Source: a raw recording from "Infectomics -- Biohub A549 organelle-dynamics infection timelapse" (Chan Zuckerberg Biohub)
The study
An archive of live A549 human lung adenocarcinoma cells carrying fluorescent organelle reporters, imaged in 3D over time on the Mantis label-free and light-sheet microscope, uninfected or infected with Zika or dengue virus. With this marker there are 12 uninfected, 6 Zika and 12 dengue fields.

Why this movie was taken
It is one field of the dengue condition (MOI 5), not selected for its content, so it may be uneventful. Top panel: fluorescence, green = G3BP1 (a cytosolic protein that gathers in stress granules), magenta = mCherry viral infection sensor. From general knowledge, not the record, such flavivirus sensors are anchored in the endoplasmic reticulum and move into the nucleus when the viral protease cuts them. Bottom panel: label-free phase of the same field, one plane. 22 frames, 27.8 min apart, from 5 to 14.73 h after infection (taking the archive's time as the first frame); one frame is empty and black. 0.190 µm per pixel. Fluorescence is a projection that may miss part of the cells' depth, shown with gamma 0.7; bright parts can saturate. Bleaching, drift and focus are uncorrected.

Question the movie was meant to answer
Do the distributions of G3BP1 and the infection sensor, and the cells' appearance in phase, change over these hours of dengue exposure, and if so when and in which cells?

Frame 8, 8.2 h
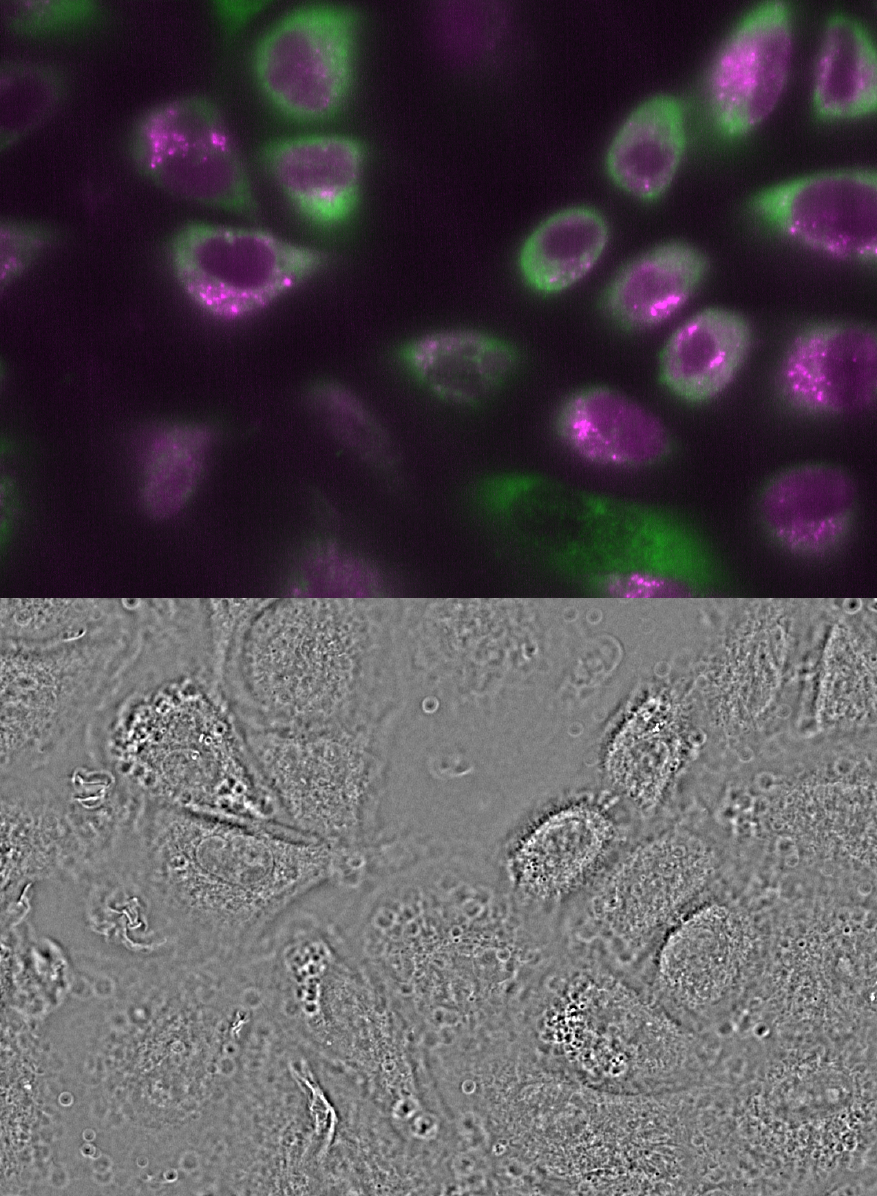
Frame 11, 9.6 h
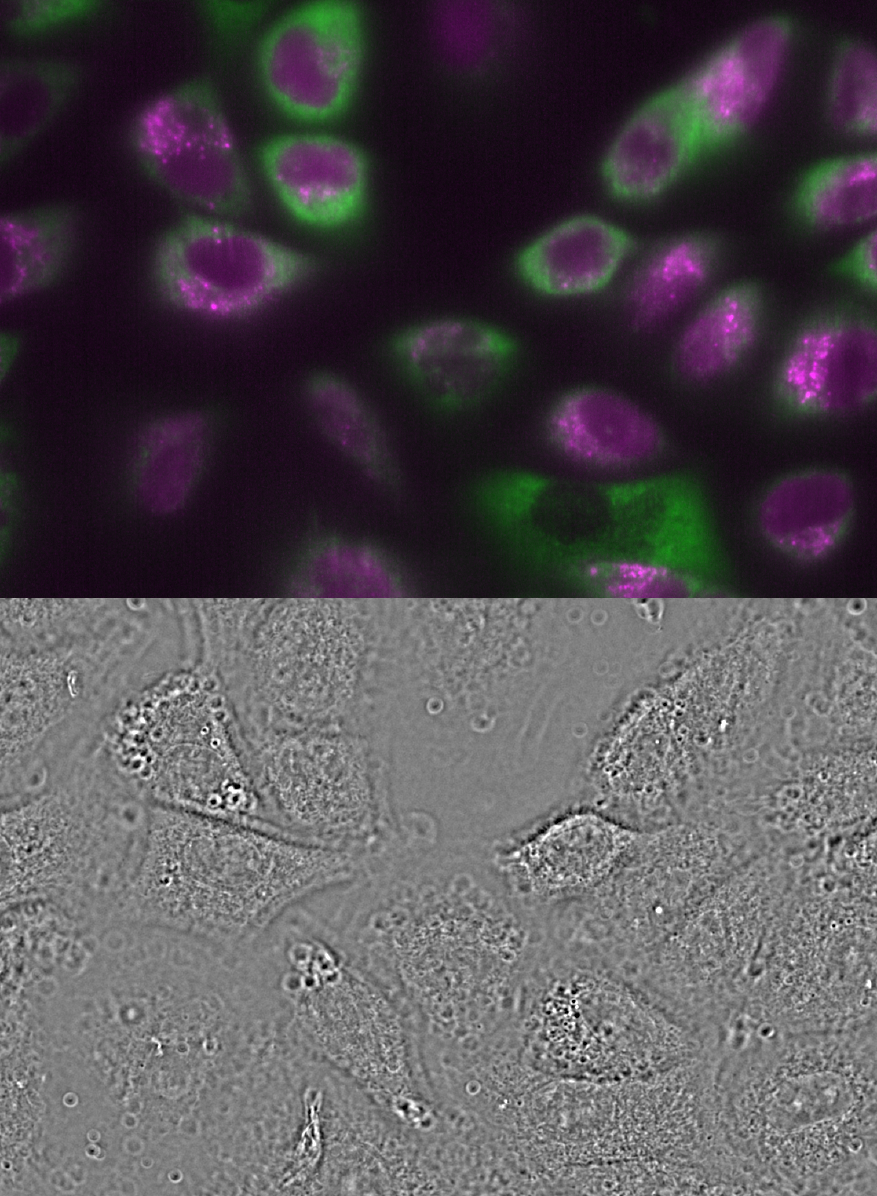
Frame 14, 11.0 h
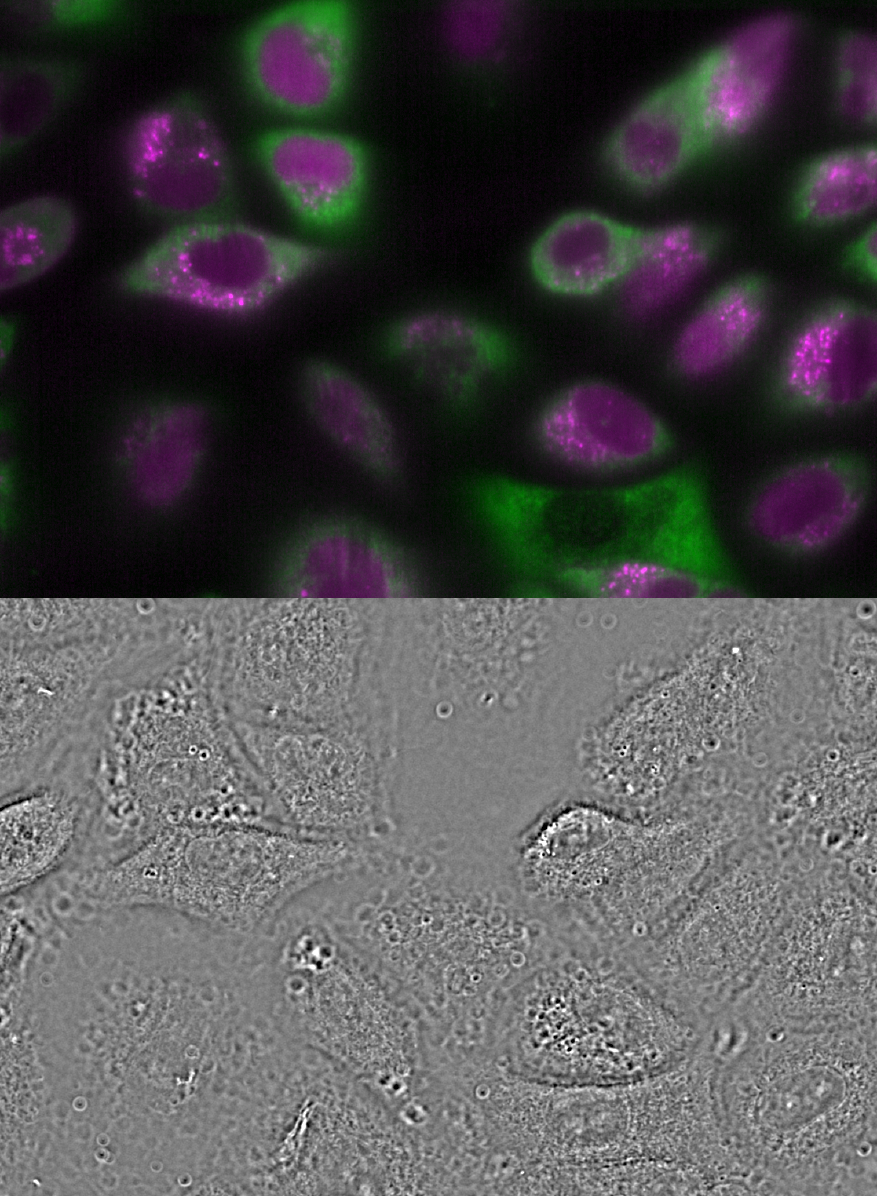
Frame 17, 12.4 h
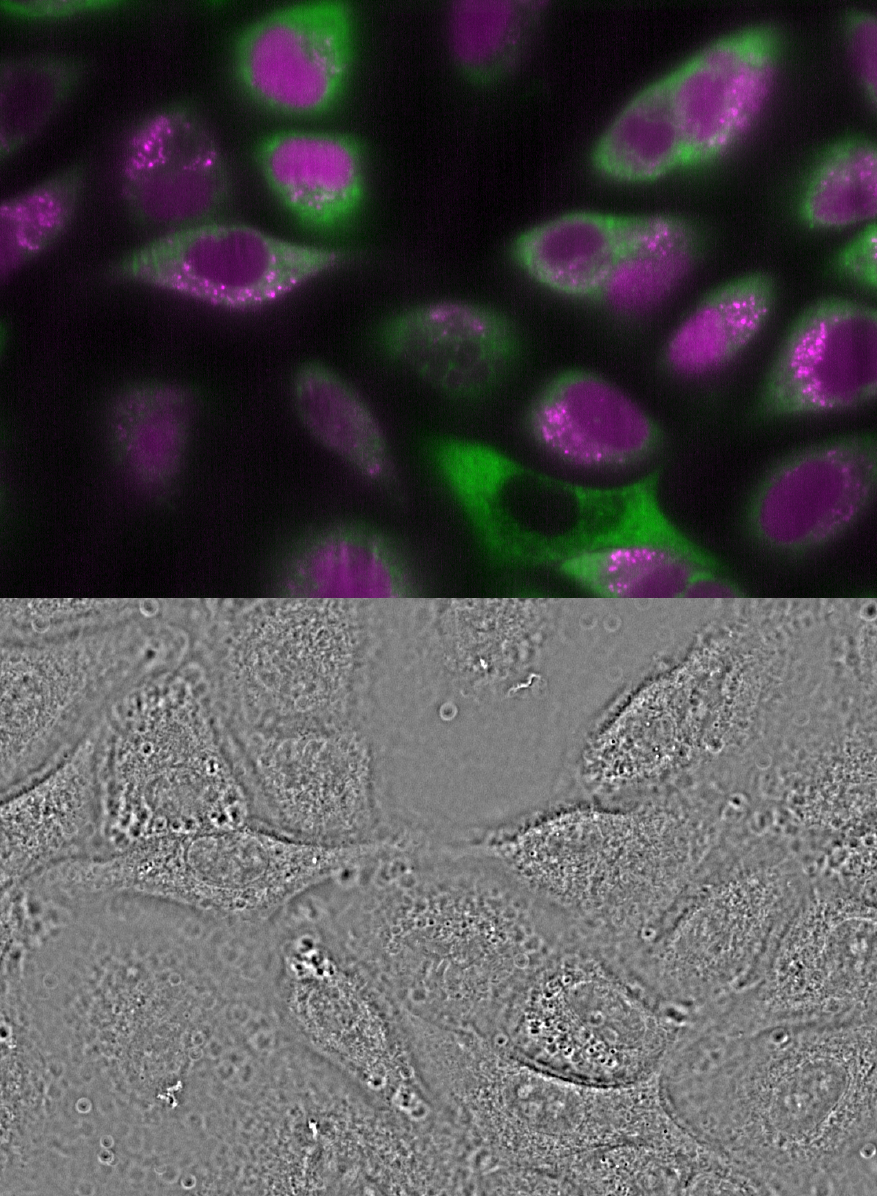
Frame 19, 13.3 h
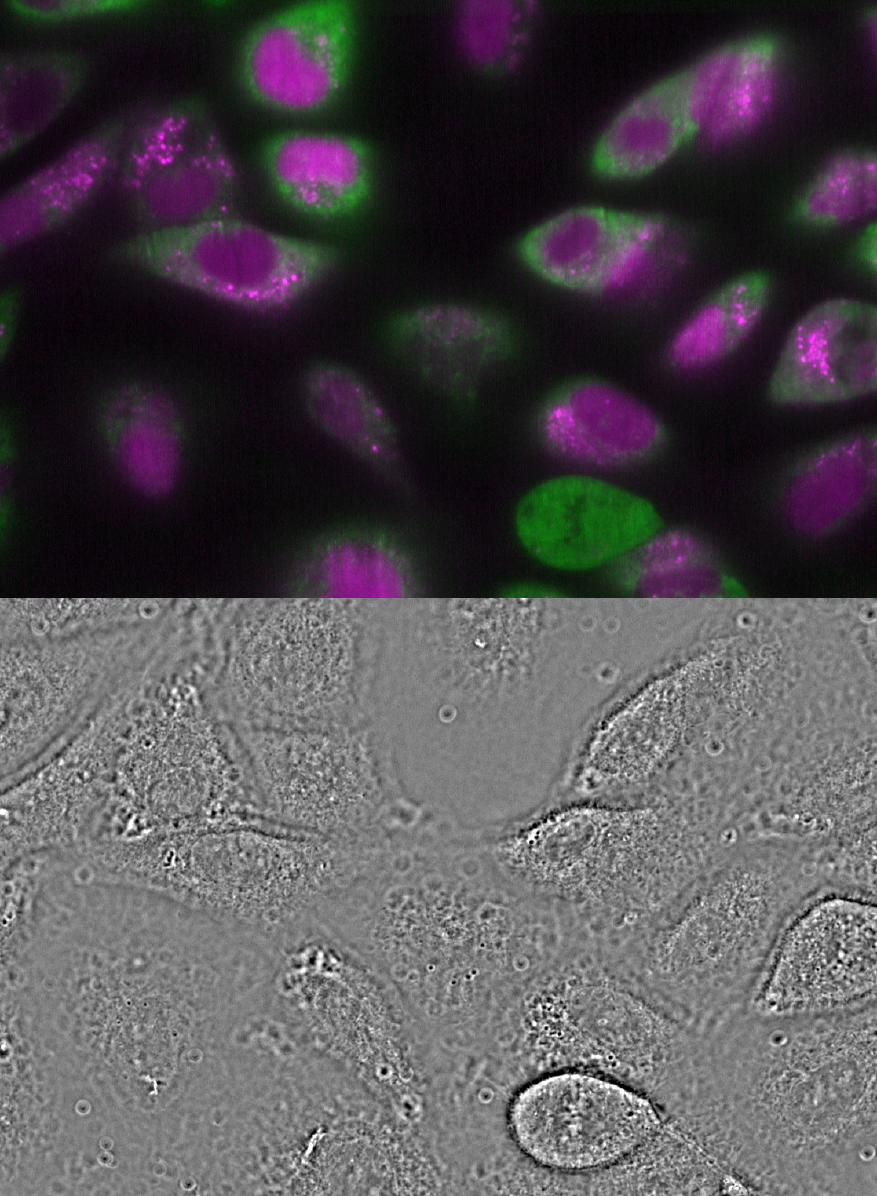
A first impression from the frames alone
Two neighbouring sister pairs, born within an hour, differ in sensor activation between pairs but agree within each pair. Seen: both mothers divide between 7.3 and 8.2 h and their daughters end up touching. From about 12 h both clump-bearing sisters gain strong nuclear sensor. Both daughters of the spindle-shaped cell stay modest, although one is pressed against a bright sister. Inference: the state was probably fixed in the mother before or at division (infection or reporter level) and shared by cytoplasmic and ER inheritance. Contact spread or local dose would predict that the touching non-sister also brightens. The stacked pair, matched in G3BP1 and rising together, could be sisters from before the recording. With only two traced pairs, chance agreement is quite possible.

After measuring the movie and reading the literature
Sister cells end with similar sensor brightness
In three dengue-exposed fields of one culture well, 10 of 12 pairs of cells seen being born from the same mother ended with similar amounts of a virus-activity sensor in their nuclei, but it is untested whether they share the infection itself or simply inherited similar amounts of sensor.

What cannot be decided comes first: these images cannot say whether sister cells share an infection state. That needs a second marker in the same cell to correct for sensor amount, and a viral stain. The available substitute, fold rise from 10.1 h, shows no detectable advantage for sisters over shuffled daughters or touching cells in 10 pairs (p=0.15), though it has little power.

What is seen is sound. In the main field a spindle-shaped cell divides at about 7 h and a clump-bearing neighbour about an hour later, and one daughter of each end pressed together. By the last frames both clump daughters have bright nuclei (638, 727) and both spindle daughters are modest (304, 251). The spindle daughters are nevertheless rising; they double, more than uninfected nuclei do. The two bright sisters cross the same level at 12.4 h and 13.8 h, the later one in a poorly focused cell overlapped by its neighbour.

Two further fields of the same well give ten more watched divisions. In 10 of 12 pairs the sisters end within 0.5 log2 units; the mean difference is 0.35 against 0.89 for shuffled daughters, and sisters are closer than touching non-sisters. Contact spread is a poor general account, yet one bright daughter resembles her touching neighbour more than her sister.

Inherited sensor amount is the leading cause, by inference. Likeness is present by 10.1 h, ring signal at that time predicts end level in 3 of 3 fields, and 3 of 4 uninfected pairs match. The clump mother already carried more sensor. However, some cells had started to brighten by 10.1 h, so this baseline is impure. Dividing by the ring leaves some sister agreement (p=0.016), which is not clear against touching cells (p=0.06) or without the two dim pairs (p=0.07).

For a state set in the mother there is one direct case: a mother whose nucleus rose before division and whose daughters both ended very bright. The clump mother showed no such rise, and another pair crossed the same level about three hours apart. Since virus was added before these divisions, shared exposure is expected.

The projection can misstate the overlapped clump daughter, and similar depth of sisters could add likeness; leaving that pair out keeps the end-level result. Tracks were placed by hand, unblinded, in one well.

The record has no paper. The nearest opened study shows sisters, not neighbours, sharing drug fate; a dengue sensor of this type is published. Ten searches found no sister comparison with such a sensor. This is a small new case of a familiar phenomenon.

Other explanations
1. Shared infection progress adds a real part (about 35-40%; compatible with the best explanation). For: all 3 of 3 watched pairs with any daughter above 500 have both above 500 (threshold chosen afterwards), against 2 of 11 touching non-sister pairs with such a cell (counted from a check values); mother P2. Against: no fold-rise advantage; P1a and P1b differ most of all pairs (948 v 578, 0.72 log2) and cross 400 about 3.2 h apart (f10, f17); clump mother B showed no rise before division (175->156). Untested: viral protein, protease activity per sensor.
2. Contact spread or local dose (about 10% as main cause). Against: A2 low beside B1; U 231-261 touching P2a 990. For: neighbour N (631-700) ends nearer to P1b (573-582) than P1b does to its sister. Not excluded for every cell, and the time is short for second-round spread.
3. Chance. Two pairs alone could be chance. Pooled end level: 12 pairs, mean 0.35 against 0.89 shuffled, p=0.0002; medians 0.37 against 0.65 for 20 touching pairs, p=0.004. Tracks and touching list were hand-made and unblinded, touching pairs share cells, fields are from one well.
4. Projection and focus. Sisters lie at similar depth and shape, which could make them look alike; this cannot be tested without the 3D stack. It could distort B1 strongly (overlap with A2) and B2 less; without pair B the end-level result stays (9 pairs, p=0.002).
5. Shared cell-cycle stage. Untested: non-sister daughters of the same age were not compared separately.

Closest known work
Nearest: PMC6299096 (opened, passages): sister colon cancer cells share fate about 80% of the time after cisplatin and equally close unrelated cells do not; same sister-versus-neighbour design, far larger numbers, different stimulus. What is left as new is only the same kind of comparison with a dengue sensor, in 12 pairs.
PMC9640912 (opened, passages): ER-anchored, NLS-bearing dengue protease sensor in U2OS cells; nuclear signal from about 8 h, absent in mock; normalised to an ER marker in the same cell, which is missing here. The passages returned do not mention daughters or sisters.
PMC7600424 (opened, passages): enterovirus version, nuclear signal normalised because expression varies between cells; no lineage in the passages returned.
PMC9910831 (opened, passages): presumed sister fibroblasts sometimes respond alike with IRF7 translocation to poly(I:C) (22.85% both, 77.15% only one); no virus, lineage inferred from proximity.
PMC5826272 (abstract only): extreme cell-to-cell variation of dengue and Zika RNA; no lineage in the abstract.

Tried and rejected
Field overlap by cross-correlation: shifts inconsistent between frames, no shared cells shown. Leaving out dim pairs Q2 and Q3 (8 pairs): end level p=0.02, absolute rise p=0.007, but baseline f12 p=0.06, ring-normalised p=0.07, fold p=0.08. Leaving out pair B (9 pairs): end level p=0.002, absolute rise p=0.004, ring-normalised p=0.04, fold p=0.14. Absolute rise favours sisters (10 pairs, mean 72 against 131 shuffled, p=0.001), but it scales with sensor amount. B1's crossing of 400 at f9 is clump contamination; sustained crossings were used. Stacked pair S1/S2 left out because sisterhood was not seen. A death reading of B1/B2 had no support in phase. Uninfected pair U1 differed at f8 (112 v 196) before converging; U2 stayed different (53 v 97); U4a was followed only to f16.

